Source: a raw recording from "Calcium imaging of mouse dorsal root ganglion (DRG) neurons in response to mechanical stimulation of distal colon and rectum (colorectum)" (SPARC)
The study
The authors remove the colorectum with its nerves and DRGs still attached, keep them in warm Krebs solution, and stimulate the colorectum mechanically (distension, fluid flow along the lining) and chemically, to characterise its sensory neurons and locate them in the ganglia.

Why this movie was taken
It is one of many recordings made to survey responses ganglion by ganglion; it was not picked for what it shows and may be uneventful. It shows an L6 DRG of mouse 20200930 (saline group; sex not given). VGLUT2 sensory neurons express GCaMP6f (brighter when calcium rises). The file name indicates graded distension, steps from 15 to 60 mmHg; "Lyr4" probably means a fourth focal layer. Only a small share of a ganglion's neurons serve the colon. Left: widefield fluorescence, reduced in size. Right: the same field aligned, each spot's rise over baseline relative to its surroundings (black none, white 7%), lightly smoothed; it hides field-wide changes, and movement, focus shifts or debris can light it up. One frame in 7 of 1225 was kept (175), so brief events can be missed. Stimulus times, frame times and scale are not recorded.

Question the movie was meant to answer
Does calcium change in any neurons of this ganglion during colorectal distension, and if so where and when?

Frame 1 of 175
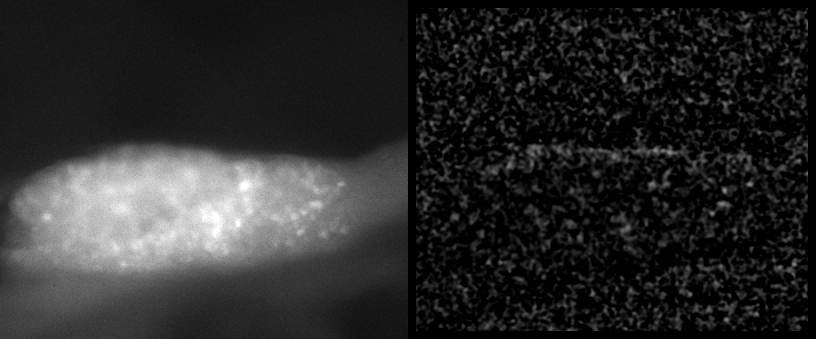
This L6 dorsal root ganglion holds the cell bodies of sensory neurons, each with one axon that splits into a branch to peripheral tissue and a branch to the spinal cord. In mice, L6 ganglia supply colorectal afferents mainly through the pelvic nerve, alongside many neurons serving other organs, skin and muscle. Distension should stretch mechanosensitive endings in the gut wall and trigger spikes. Where those spikes invade the soma, calcium enters through voltage-gated channels and GCaMP6f brightens, so firing that began in the colorectum can be read here. Graded pressure could separate low-threshold from high-threshold afferents.

The ganglion now looks quiet. Its VGLUT2 neurons glow at rest, with small bright somata clustered toward the end that tapers into a nerve or root, and blurred cells elsewhere lying outside the focal plane. That resting brightness mixes indicator level, resting calcium and depth, so a bright cell is not necessarily a firing one. The rise-over-baseline map shows no clear soma-shaped increase: a few faint spots among the bright somata barely exceed the noise, and the thin line along the ganglion's margin fits a slight tissue shift. Which neurons, if any, serve the colon cannot yet be told.

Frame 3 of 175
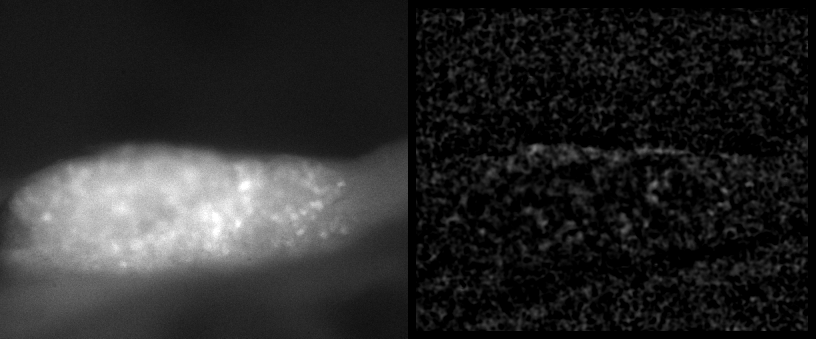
One neuron beside the bright soma, where the ganglion begins to taper, may just be starting to raise its calcium: its GCaMP6f was flat in frames 1 and 2 and stands about 2.5% higher at frame 3. That is several times the frame-to-frame noise, and it would fit the first spikes of a burst invading the soma, but a single frame cannot yet separate a burst from a chance fluctuation. The faint, partly crescent-shaped signal around the same place was already present in the first frame, so part of it is probably a small offset of the tissue, as is the persistent line along the ganglion's margin.

The resting glow of the other neurons is unchanged, and none shows a calcium rise that stands clear of its neighbours. The ganglion itself has not moved. Because the pressure at this moment is unknown, the general quiet could mean that distension has not begun or that these cells do not respond to it.

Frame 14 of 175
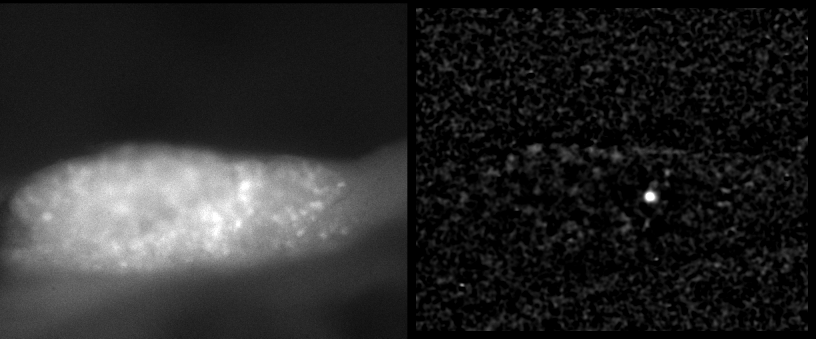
One neuron near where the ganglion begins to taper has raised its calcium, the first convincing response here. GCaMP6f brightens in a compact, soma-sized spot from frame 3, touches the map's 7% ceiling by frame 5 and levels off by about frame 7. In the fluorescence itself it holds roughly 10 to 14% above rest through frame 14, so the plateau is real and not made by the ceiling. Spikes opening voltage-gated calcium channels at the soma are the probable source, and the long elevation suggests repeated firing.

At about frame 8 the whole ganglion shifts sideways by about 1% of its length and stays there, while a few pinpoint marks fixed to the camera appear. Filling the colorectum could pull on the nerve in this way, so this may be the start of a distension step. If so, the neuron's calcium began to rise about five kept frames earlier and was already at its plateau, which argues against the step as its trigger, unless pressure rose before the tissue moved. Spontaneous firing, or a stimulus elsewhere, fits that order better. Other neurons show no comparable rise.

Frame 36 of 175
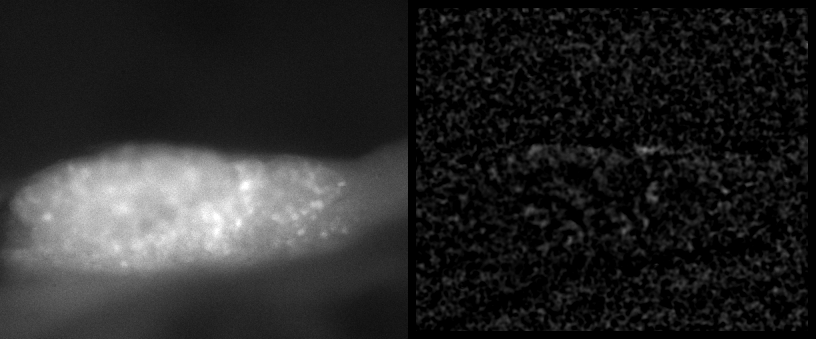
The responding neuron ends its long calcium elevation, then raises its calcium again, briefly and more weakly. GCaMP6f stays on an uneven plateau, roughly 9 to 14% above rest, to about frame 23, falls steadily to about 1% by frame 31, climbs again to about 5% at frame 34 and is near 2% at frame 36. A plateau followed by a quicker fall suggests firing that continued and then stopped, with pumps, exchangers and stores clearing the calcium. The second rise has the same compact place and falls over a few frames as the first did, so a short second burst is probable.

The ganglion keeps its small displacement until frame 31 and returns to rest at frame 32. The main response was therefore already failing while the presumed load was still held. The second rise begins just as the load is released: an off-response to unloading is possible, but a chance second bout is not excluded by one event. The crescent beside the soma brightens and fades with this second rise, so it is not only displacement. No other neuron shows a clear soma-shaped rise.

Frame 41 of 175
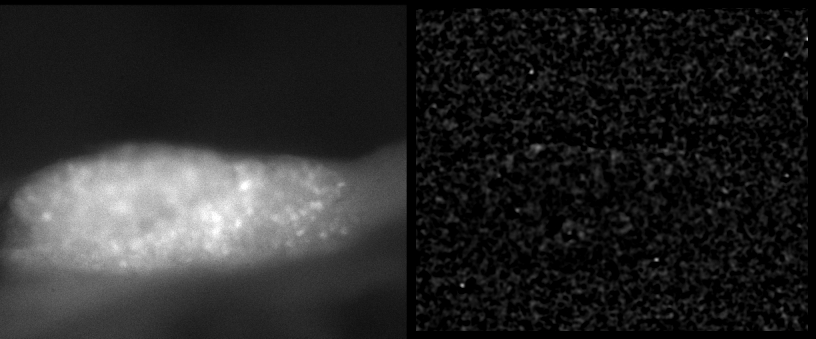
The neuron that responded now returns to rest: the remainder of its second, weaker calcium rise clears by about frame 39, taking the faint crescent with it. Its spiking has probably stopped or become too sparse for GCaMP6f to report at the soma, although a brief burst between kept frames could be missed. No other VGLUT2 soma brightens clearly above the noise.

At frame 40 the ganglion shifts sideways again, farther than at frame 8, after resting in place since frame 32. The pinpoint marks return at the same moment and in the same places, some of them outside the ganglion; they are spots left bright when specks fixed to the camera no longer cover the same tissue. A second, larger displacement after a short rest would fit a second, stronger distension step pulling on the nerve, though bath flow or handling could also move the tissue. The responder does not rise at this onset, which weakens the case that distension drove its earlier activity.

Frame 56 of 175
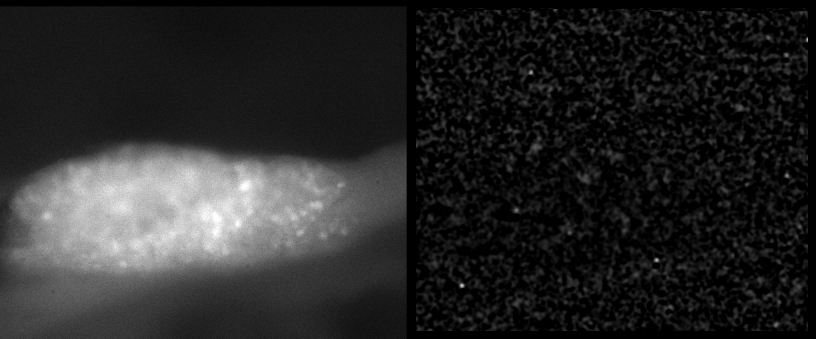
The ganglion stays displaced, by about 1.6% of its length and creeping slightly further, and the earlier responder shows no calcium rise. If this is a second, stronger distension step, neither its onset nor its hold drives that afferent enough for GCaMP6f to report.

The only possible new activity is a weak, diffuse brightening in the broad part of the ganglion, below its upper margin. It emerges over frames 43 to 49, after the shift itself, is clearest around frames 49 to 53, and persists faintly at frame 56. It could be a small calcium rise in a neuron below the focal plane, blurred and diluted by the glow of its neighbours; its lag behind the movement leaves room for that. Continued creep or a slow focus change would look similar, and at about 1% the patch is far weaker and less compact than the first response, so I would not call it firing yet.

The pinpoint marks keep the same places with no decay, as camera-fixed specks should while the tissue is held off its resting position.

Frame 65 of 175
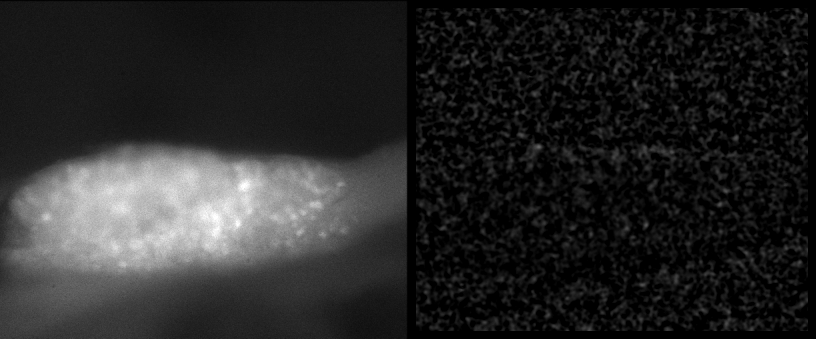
The ganglion remains displaced until frame 64 and then, at frame 65, springs back to its resting position within one kept interval, as if a held load had been released. No VGLUT2 neuron shows a compact calcium rise, and the earlier responder, near the start of the taper, stays near baseline through the rest of the hold and at the release. If this was a distension step, its afferent did not visibly encode it, and the release did not reproduce the brief rise seen after the first one.

The faint patch in the broad part lingers weakly to about frame 64 and begins to fade at frame 65, as the tissue returns. Rising and falling with the displacement, it could be a focus or displacement effect, or a deep neuron active while the load lasts; this single cycle cannot separate the two. The faint line over the tapering part of the upper margin and the loss of the pinpoint marks both belong to the resting position, not to a new displacement.

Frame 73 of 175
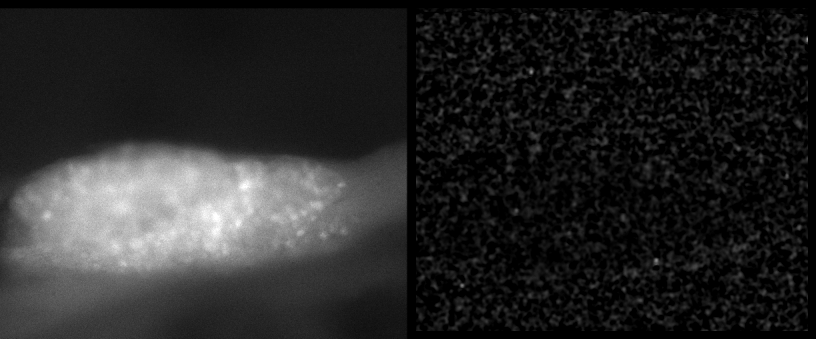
The ganglion rests in its original position from frame 65 to 72, and at frame 73 it is displaced again, abruptly and farther than before, by a little over 2% of its length. No VGLUT2 neuron raises its calcium in the rest period or at this onset, and the earlier responder near the start of the taper stays at baseline, although a brief burst between kept frames could be missed.

The faint line along the upper margin at frames 66 to 72 and the absence of the pinpoint marks belong to the resting position; the line goes and the marks return as the tissue is moved at frame 73. The shifts at frames 8, 40 and 73 come about 32 kept frames apart and each is larger than the last. Random drift would not be so regular, so graded filling of the colorectum, pulling through the attached nerve, is now the likeliest cause, even though the pressure was not recorded. The weak patch in the broad part dies away to the noise over the rest, as either refocusing or recovery of a deep neuron would allow.

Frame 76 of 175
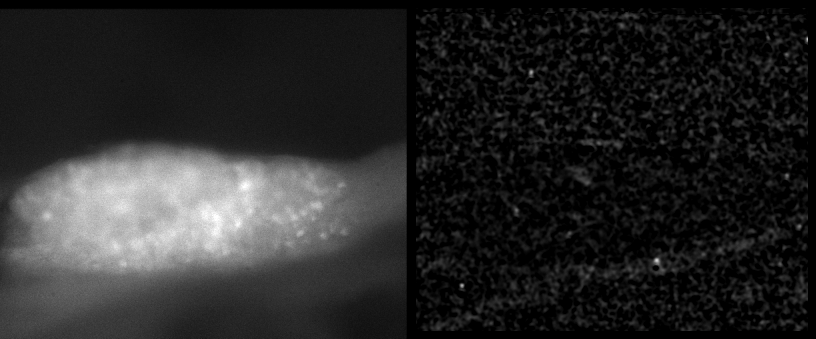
The ganglion is held in its third and so far largest displacement, about 2.4% of its length, and no VGLUT2 neuron shows a convincing calcium rise. After the shift at frame 73, faint brightening appears along part of the upper margin and along the lower margin toward the nerve or root. Calcium entry driven by spikes should fill individual somata, whereas this signal follows tissue edges. One pinpoint mark also sharpens into a bright-dark pair, as expected when a camera-fixed speck covers new tissue and uncovers the old.

A weak, slanted patch appears in the broad part below the upper margin, in the same place as the faint patch of the previous hold and somewhat stronger. It is elongated, far fainter than the first response and not clearly a soma. Displacement or refocusing explains it well, but its return with a larger load is also what a deep, pressure-sensitive neuron would show. The earlier responder, near the start of the taper, stays near baseline.

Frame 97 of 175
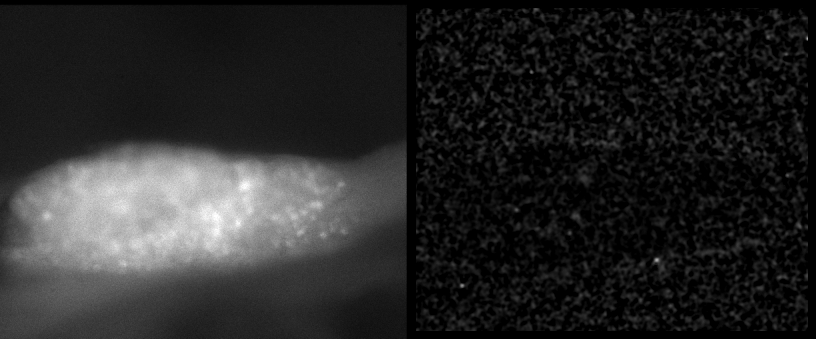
The ganglion is held displaced through frame 96, then starts back toward rest at frame 97, a hold of about 24 kept frames like the two before it. Its neurons remain quiet: the brightening along both margins persists through the hold and fades with the return, and the fixed mark loses its dark partner at the same time.

The slanted patch in the broad part holds at about the same weak level and fades with them, without becoming a compact soma. Displacement or refocusing remains likely, but shared timing cannot exclude a deep neuron, because a pressure step that moves the ganglion could also drive an afferent for as long as it lasts.

The earlier responder stays near baseline throughout. In this kind of preparation, afferents that respond to low distension also respond to higher steps (PMC6513768), so silence during two larger displacements makes it unlikely that the first one drove its long response, provided the displacements do mark pressure. A small, faint spot in the broad part, visible at frames 96 and 97, barely exceeds the noise, so I would not count it as a response.

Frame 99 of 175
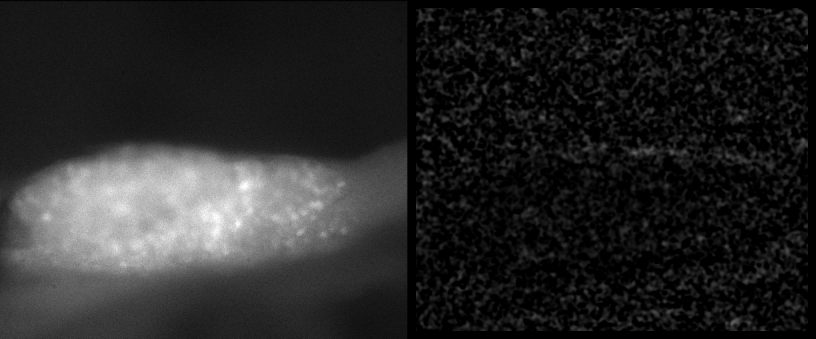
The ganglion completes its return to the resting position at frame 98, and none of its VGLUT2 neurons shows a calcium rise through frame 99. The pinpoint marks and the faint lower-margin line vanish together, while a faint line appears along the upper margin over the tapering part. The same exchange occurred at frame 65, and it marks unloading. Repeated return to the same place, after holds of similar length, suggests a load applied and released in steps rather than drift; filling and emptying the colorectum through the attached nerve would do this.

The small spot in the broad part at frame 97 disappears with the shift, so it gives no evidence of firing. The earlier responder near the start of the taper stays at baseline. Its brief rise after the first release was not repeated at frame 65 or here, so a consistent off-response to unloading is not supported.

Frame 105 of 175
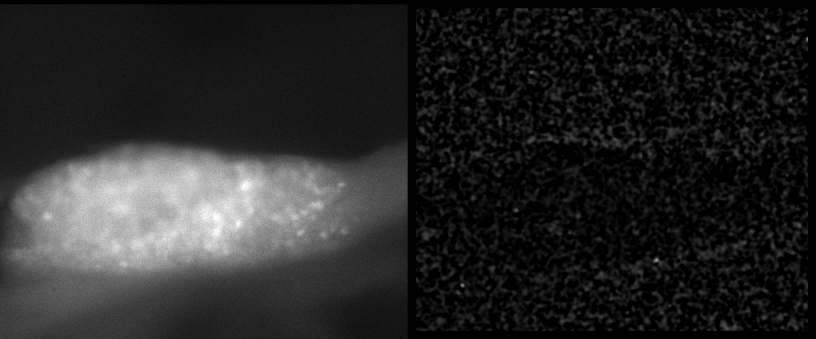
The ganglion's VGLUT2 neurons stay quiet while the tissue rests from frame 98 to 104, and at frame 105 it begins to move again. The faint line along the upper margin over the tapering part belongs to the resting position; it narrows to a short streak by frames 103 and 104. At frame 105 it gives way to a weaker line nearer the broad part, just as the pinpoint marks return. This is the exchange seen at frame 73, and it comes about 32 kept frames after it, so a fourth loading step is probably starting on the same schedule.

No soma brightens at rest or at this onset, and the earlier responder, near the start of the taper, stays at baseline. Its activity up to about frame 38 remains the only convincing response so far. If the regular shifts mark distension, that cell was silent at the onsets of the second and third steps and throughout their holds, which leaves spontaneous firing, or input from another organ, as the better explanation.

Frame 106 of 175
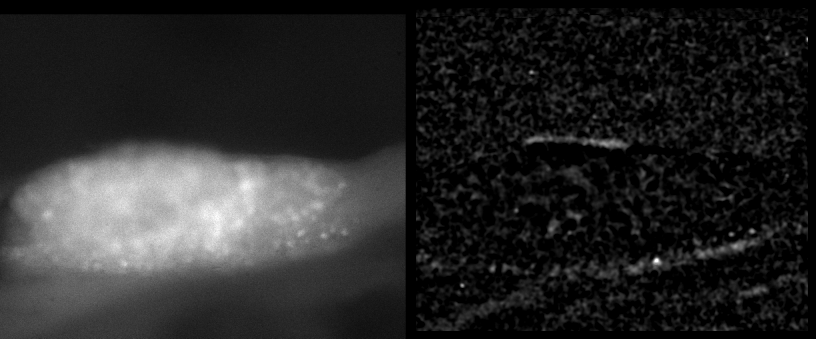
The ganglion has just made its largest shift so far, to nearly 4% of its length, and no VGLUT2 neuron shows a convincing calcium rise with it. Started at frame 105 and almost complete now, it continues the series of regularly spaced, growing displacements, so it probably marks the fourth and strongest distension step. Both margins and the tissue beneath the ganglion brighten together. Somata along the lower edge look sharper and those in the broad part blurrier, so the ganglion probably tilted or changed depth as well.

Two small spots near the taper lie on somata already bright at rest. They had also risen, more weakly, with each earlier shift, in proportion to its size. Sharper focus explains them best, though simultaneous calcium entry cannot be excluded. The brightest spot, on the lower margin, sits where a camera-fixed mark appeared at every earlier shift, so it is not a new soma. The patch below the upper margin returns too, and two more blurred pieces appear deeper in the broad part, again without a clear soma shape.

The earlier responder, near the start of the taper, shows no rise.

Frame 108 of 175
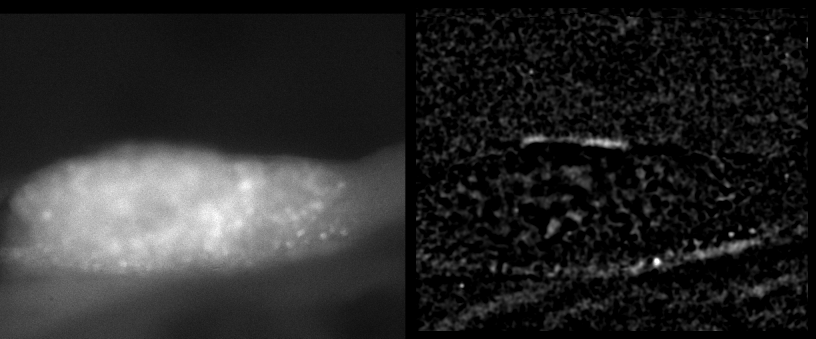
The ganglion is held in its new position, and none of its VGLUT2 neurons yet shows a calcium rise that can be separated from that movement. The signals along both margins strengthen a little by frame 107 and then nearly hold, so the tissue is settling under a maintained load. The two spots on bright somata near the taper reached their level with the movement and do not decay, which fits sharper focus better than a burst of spikes.

The weak patch below the upper margin and the two blurred pieces deeper in the broad part become clearer as the margins do. Displacement or refocusing still explains them best, although a deep neuron remains possible for the first, which has appeared in each of the last three holds. The bright compact spot on the lower margin is a camera-fixed mark against the newly placed tissue edge, so its strength says nothing about firing.

The earlier responder stays near baseline; if this is the highest pressure, it drives no detectable firing in that cell so far.

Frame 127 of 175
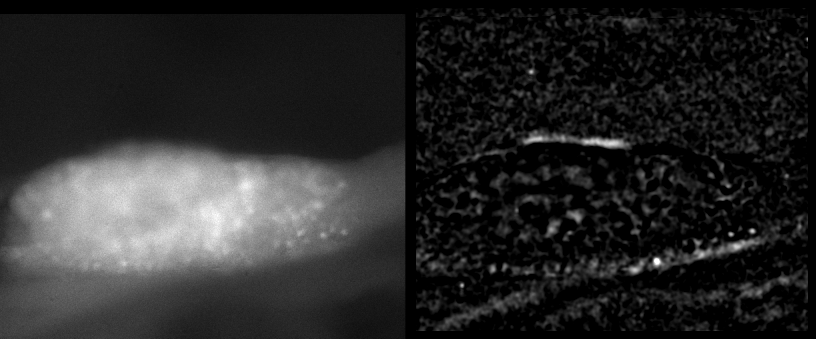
The ganglion stays held in its displaced position, and no VGLUT2 neuron begins a convincing calcium rise. The margins creep slightly further: the line along the upper edge strengthens a little and extends faintly around the broad end, so the tissue is probably still yielding slowly under a maintained load, or drifting in focus.

The two spots on bright somata near the taper keep nearly the same strength throughout, as do the two blurred pieces deeper in the broad part. Afferents usually slow their firing during held stretch, so such steady signals fit displacement or refocusing better than spikes. The patch below the upper margin behaves slightly differently: it weakens by about a fifth after frame 116 while the margins still strengthen. A deep neuron adapting to held pressure could do this, but the change is too small and too close to moving tissue to decide.

The earlier responder remains near baseline. If the colorectum is being held at its highest pressure, neither the onset nor the maintained distension has detectably driven that cell.

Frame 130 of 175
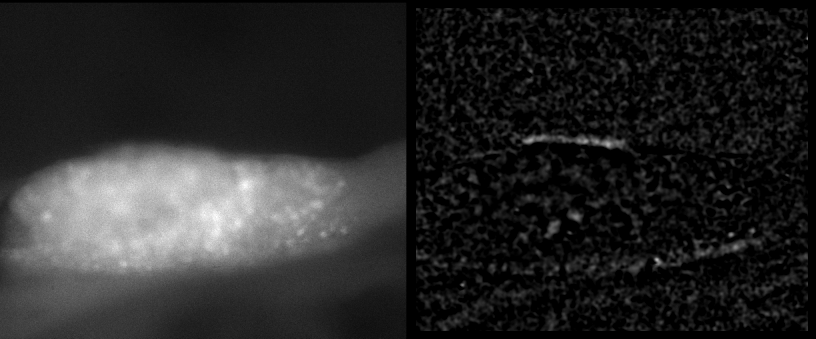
The ganglion is released from its displaced position, and no VGLUT2 neuron starts a calcium rise. It holds its place to frame 129 and at frame 130 has recovered more than four fifths of the displacement within one kept interval, a recoil as abrupt as the loading. The hold lasted about 24 kept frames, like the three before it, so this is probably the end of the last distension step.

The two spots on bright somata near the taper collapse within this same interval. The first responder needed about seven frames to lose its calcium signal, so such a sudden loss fits refocusing and speaks strongly against calcium being cleared. The compact spot on the lower margin breaks into an irregular remnant as the camera-fixed speck covers its usual tissue again.

The weak signals in the broad part dim more slowly, as does part of the upper margin, so incomplete return can explain them; slow recovery of a deep neuron is not excluded. The earlier responder stays near baseline, showing no visible response to unloading so far.

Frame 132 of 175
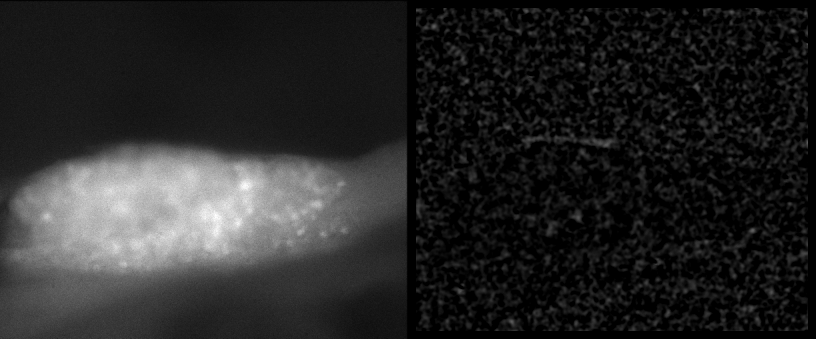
The ganglion settles almost fully back to its resting position, and no VGLUT2 neuron raises its calcium as it does so. The large return at frame 130 is followed by a slower tail: the lower margin is nearly lost by frame 131, while the upper margin weakens stepwise and only a thin trace remains at frame 132. A fast recoil followed by slow creep is typical of soft tissue released from a load, although a focus drift could look similar.

The two blurred pieces deep in the broad part fade in step with the upper margin, which supports incomplete return as their cause. The separate patch below the upper margin fades too and is close to the noise; its decline over a few frames would suit either the last settling of the tissue or a weak calcium signal being cleared.

The earlier responder, near the start of the taper, stays at baseline. If this was the end of the strongest distension, its afferent gave no detectable response to the release, unlike the brief rise it showed at the first one.

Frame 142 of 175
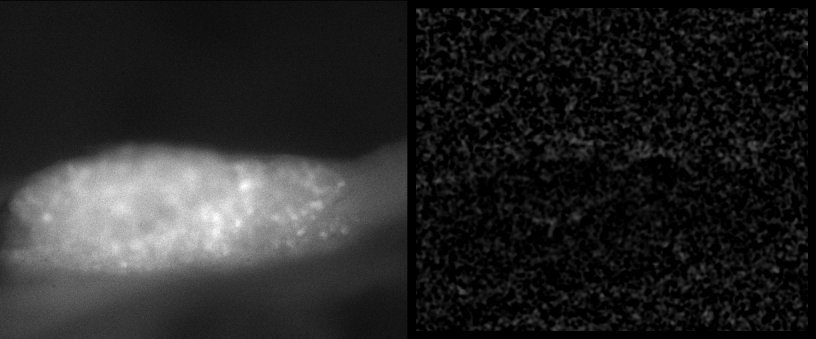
The ganglion finishes settling after the apparent unloading, and its VGLUT2 neurons stay quiet. The thin line along the upper margin weakens through frames 134 and 135 and breaks into a diffuse haze from about frame 137, so the tissue probably creeps the last small distance toward its resting position, with a slight residual offset or focus change.

In the broad part, a faint remnant of the two blurred pieces flickers near the noise and is still just visible at frame 142, after the sharp margin line has gone; the patch below the upper margin has been lost since about frame 136. The first responder lost nearly all its main calcium signal in about seven frames, so a remnant that shows no steady decay fits incomplete return better than calcium being cleared from a deep neuron, though it is too weak to be sure.

The earlier responder, near the start of the taper, remains at baseline. No delayed firing followed the release, so whatever load was removed left no detectable after-discharge in these somata.

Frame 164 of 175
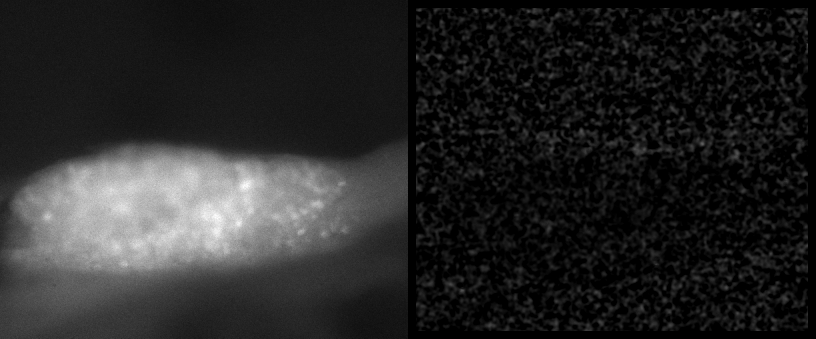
The ganglion is at rest: no VGLUT2 neuron raises its calcium above the noise, and the earlier responder, near the start of the taper, stays at baseline. Any spiking in these afferents is too sparse for GCaMP6f to show at the soma, or too brief to fall on a kept frame.

The faint remnant of the two blurred pieces in the broad part is lost in the noise by frame 146 and does not return, while a faint haze along the upper margin comes and goes. The pieces were already so weak that their loss cannot separate the last settling of the tissue from the last calcium being cleared from a deep neuron, though displacement remains likelier.

With the tissue nearly still, this stretch is a cleaner test for firing than the displaced periods were, and it reveals no ongoing spontaneous activity. The responder's long rise and brief second rise therefore look less like part of a frequent spontaneous rhythm. A rare bout remains the better explanation, however, because the long rise began before the first displacement and did not recur during three larger ones.

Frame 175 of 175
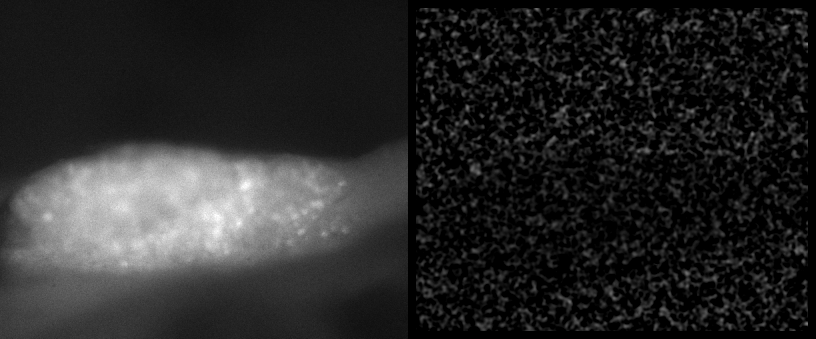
A second neuron may be starting to raise its calcium as the recording ends. One faint, roughly soma-sized patch near the upper edge of the broad end brightens from about frame 170 and climbs without a break through frame 175, to about 2.5% above its recent level and well above the noise. The tissue there is not moving and nothing else in the ganglion rises with it, so calcium entry is more likely than displacement. The movie ends before it can peak or decay, so it stays a probable onset only. It comes more than 40 kept frames after the last apparent unloading, which does not suggest a direct response to distension.

The earlier responder, near the start of the taper, is still at baseline, and the faint upper-margin line comes and goes without visibly exciting any soma. The coarser grain at frame 175 also covers areas outside the tissue, so it is noise.

Overall, one neuron responded clearly: a long rise from frame 3 to about 31 and a weaker one peaking at frame 34. The long rise began before the first of four displacements and did not recur in the larger three, so distension is an unlikely cause.

